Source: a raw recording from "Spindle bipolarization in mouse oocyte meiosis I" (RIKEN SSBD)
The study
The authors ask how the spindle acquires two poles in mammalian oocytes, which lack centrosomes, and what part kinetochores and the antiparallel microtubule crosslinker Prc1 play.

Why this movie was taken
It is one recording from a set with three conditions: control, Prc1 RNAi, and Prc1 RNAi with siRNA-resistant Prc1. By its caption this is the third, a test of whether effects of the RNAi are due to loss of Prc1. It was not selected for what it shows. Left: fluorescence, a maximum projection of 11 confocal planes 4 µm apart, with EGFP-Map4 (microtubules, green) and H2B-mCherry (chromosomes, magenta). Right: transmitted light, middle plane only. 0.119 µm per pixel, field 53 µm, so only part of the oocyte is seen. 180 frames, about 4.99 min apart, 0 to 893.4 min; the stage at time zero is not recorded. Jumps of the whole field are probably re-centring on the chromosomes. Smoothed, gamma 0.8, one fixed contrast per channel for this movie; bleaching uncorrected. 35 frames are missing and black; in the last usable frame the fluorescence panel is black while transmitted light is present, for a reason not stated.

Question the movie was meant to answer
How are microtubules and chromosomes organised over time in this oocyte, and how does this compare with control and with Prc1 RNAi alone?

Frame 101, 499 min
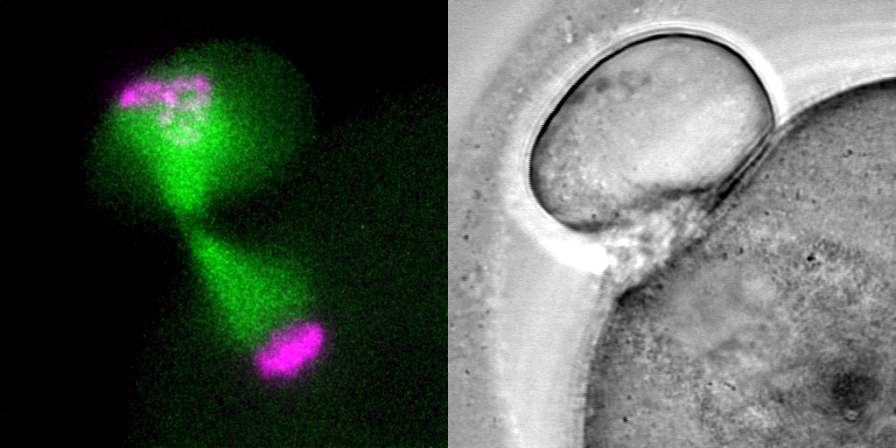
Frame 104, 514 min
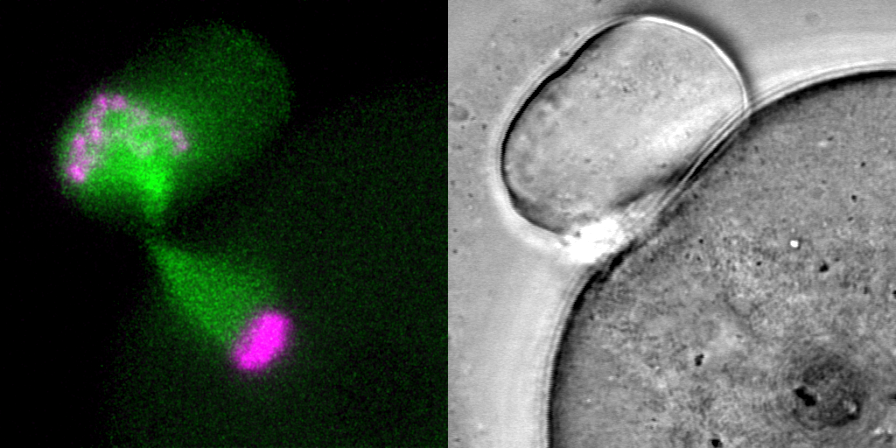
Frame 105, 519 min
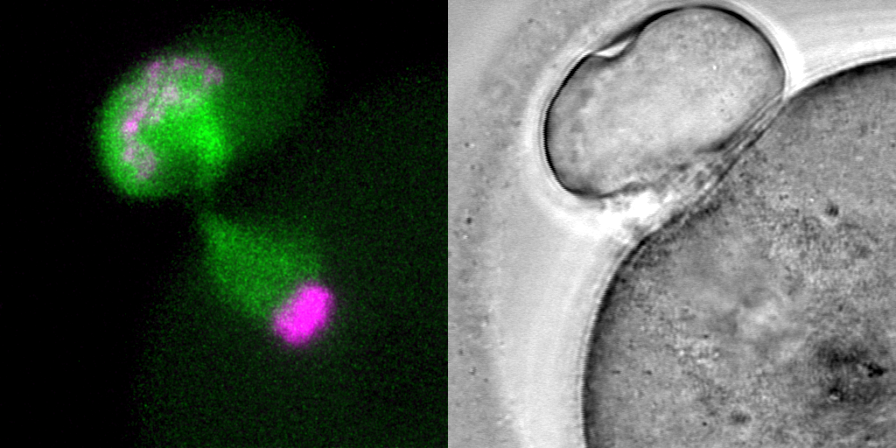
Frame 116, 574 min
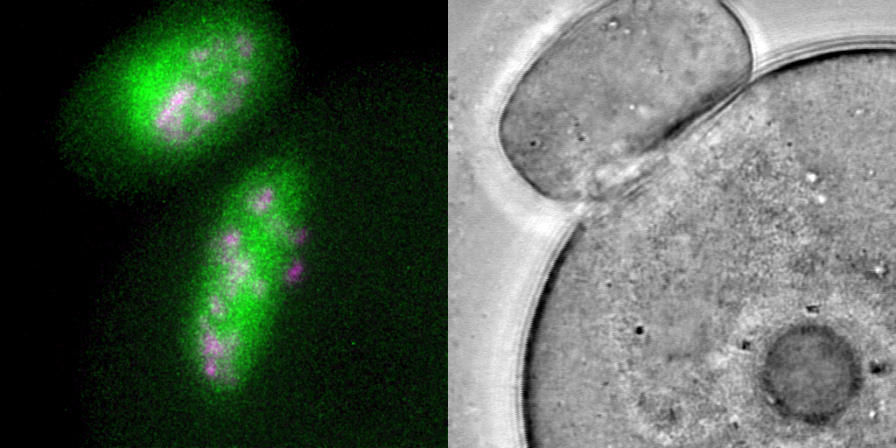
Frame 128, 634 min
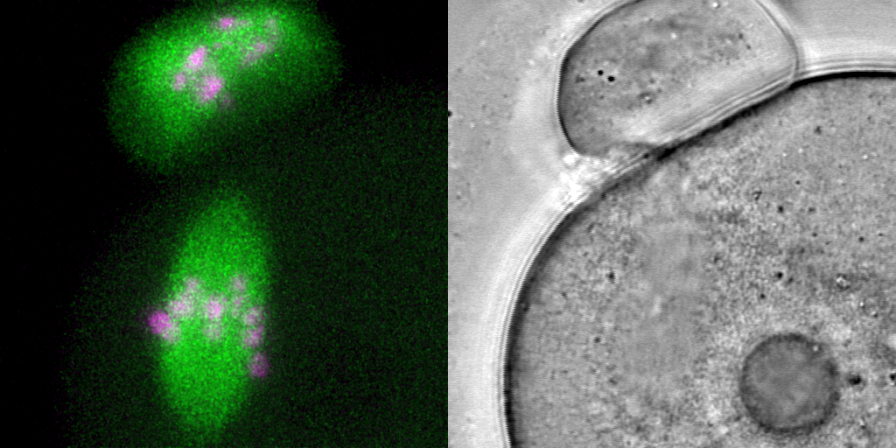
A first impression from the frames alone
The meiosis II spindle takes the long axis of the leftover chromosome plate, then the chromosomes re-form a band across it. Frames: the packed plate turns about 20° and becomes a straight H2B bar at 554–559 min. Map4 brightens as a sheath around it, and the array elongates along the bar at 65–70° to the old half-spindle. By about 614 min the chromosomes lie in a band across this new axis. Inference: chromatin shape may template the first microtubule axis, so the anaphase plate's orientation could set the meiosis II axis without inheriting a pole. One mass leaves the bar sideways at the start, joined to it by faint H2B, so dispersal may begin at the edge. The background does not explain how this axis is chosen.

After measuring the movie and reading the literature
Second spindle forms along the leftover chromosome plate
In one of three mouse eggs filmed, microtubules for the second division wrapped a packed bar of leftover chromosomes and lengthened along it, and the chromosomes spread out and then gathered in a band across that axis; whether the bar set the direction could not be tested.

The tests that would show what sets this axis could not be run: there is no 3D stack, no marker for pole material, no altered chromatin shape, one movie per condition, and the frames that hold the order of events (110, 111, 115) are black. What follows is a description of one oocyte out of three.

After the first polar body forms, the chromosomes left in the oocyte must build a second spindle without centrosomes. Here the plate lies at 52–55° at f106–109 and its core at 76–77° at f112–113. Map4 is a faint rim at f109 and coats both flanks at f112–113. The array lies at 68–83°, about 60–79° from the old half-spindle, and lengthens from 15 to 31 µm. The chromosomes spread with it, from 12 to 28 µm, and form a band across it by f123, about 609 min. The observation is confirmed.

The first reader suggested that plate shape sets the axis. Early agreement means little, since microtubules formed beside chromatin take its outline, and at f112–114 the array is only 2–3 µm longer. Later the two lengthen together. In the control the array first elongates near the old spindle axis, across the original plate at 102–108°.

Some measurements favour the reader. At f112 the bar core is much more elongated than the array (aspect 3.4–3.8 against 1.3). The control's loosened mass is within about 15° of its first array at f114–117, and that array later turns to about 100–113°, near the original plate angle, before moving on to 83°. In Prc1 RNAi, H2B turns before Map4 at f120, although Map4 there includes the old half-spindle. I therefore call the interpretation undecided rather than refuted. The movies differ in condition, and nothing here ties a difference to Prc1.

Projection could produce part of this: a tilted or edge-on disc looks like a bar, and 11 planes 4 µm apart hide its depth. It could not easily produce the joint lengthening and later band. Drift is unlikely; the cell turned about 4° by eye.

The cortex is a rival, as metaphase II spindles lie parallel to it, but the tangent is 54°, 14–29° from the array.

The nearest paper I opened, PMC6680117, already reports outward movement and return in prometaphase II from 3D tracking, and the source paper reports fast MII bipolarisation. What is left is a shared axis in 1 of 3 oocytes. I put templating at 15% for this oocyte and 10% as a novel finding. Plate and first-array axes in 3D at about 1 min spacing in many oocytes would decide.

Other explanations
Probabilities for what set the axis; with self-organisation 50% and other 5% they sum to 100%. All are judgements.
1. Chromatin shape templates it, 15%. For: the four points listed as 'against' above. Against: control first array across the original plate; Map4 already rims the plate at f109; lengthening is joint; order falls in black frames.
2. Cortex or polar body, 20%. For: metaphase II spindles lie parallel to the cortex (PMC8448345); the tangent is 54° at f112–116 (hand-picked rim). Against: the array is 14–29° from it, further than from the bar, and the set is about 14–15 µm deep.
3. Old pole material or MTOCs, 10%. No marker. Against: no Map4 focus at the bar's ends at f112–113.
Measurement explanations, not in the sum: a tilted or edge-on disc in a projection looks like a bar, and may account for some of the turn and angle agreement; drift or whole-cell rotation is unlikely (about 4° by eye).

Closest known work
Nearest, PMC6680117 (opened, passages): mouse oocytes, 3D tracking; early in prometaphase II chromosomes move toward the poles, then return to the equator. Same: spread then band. Differs: centromere and chromatin markers in the figure described, no relation between plate axis and new spindle axis in the passages read. Left as new: only that the plate and new array shared an axis in one oocyte.
PMC7253481 (opened, passages): source paper, fast MII bipolarisation; no axis analysis found.
PMC8448345 (opened, passages): metaphase II spindle parallel to cortex; rotation studied is in anaphase II.
PMC2556383 (opened, passages): Ran and TPX2 in MII assembly; no axis choice in what I read.
PMC3246454 (opened, passages): RCC1 beads direct bipolar spindles in frog extract; cites Dinarina 2009 and Gaetz 2006, whose titles concern chromatin shape or arrangement. Those two were not found or read and could make even the idea known.
PMC2664963 (not opened, abstract only): DNA beads induce bipolar spindles in mouse eggs.

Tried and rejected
Tests the claim needs and that could not be run: 3D angle of plate and array (projection only); bar before or after array elongation (f110, 111, 115 black); MTOC marker; change of chromatin shape; many oocytes (one movie per condition).
Rejected measurements: automatic cortex fit (residual 10–12 px, radius 11–14 µm), replaced by hand-picked rim points (residual 1–3 px). First control segmentation after f113 cut off or mixed the two sets and was replaced by components; in a check f99–109 merged both sets, so early plate angles come from a check, where f97 and f99 (73°, 98°) are earlier in anaphase. Control arrays are close to round (aspect 1.3–1.8), so their angles are soft. Polar-body arrays were not used because cytoplasm and cell shape affect their outline.

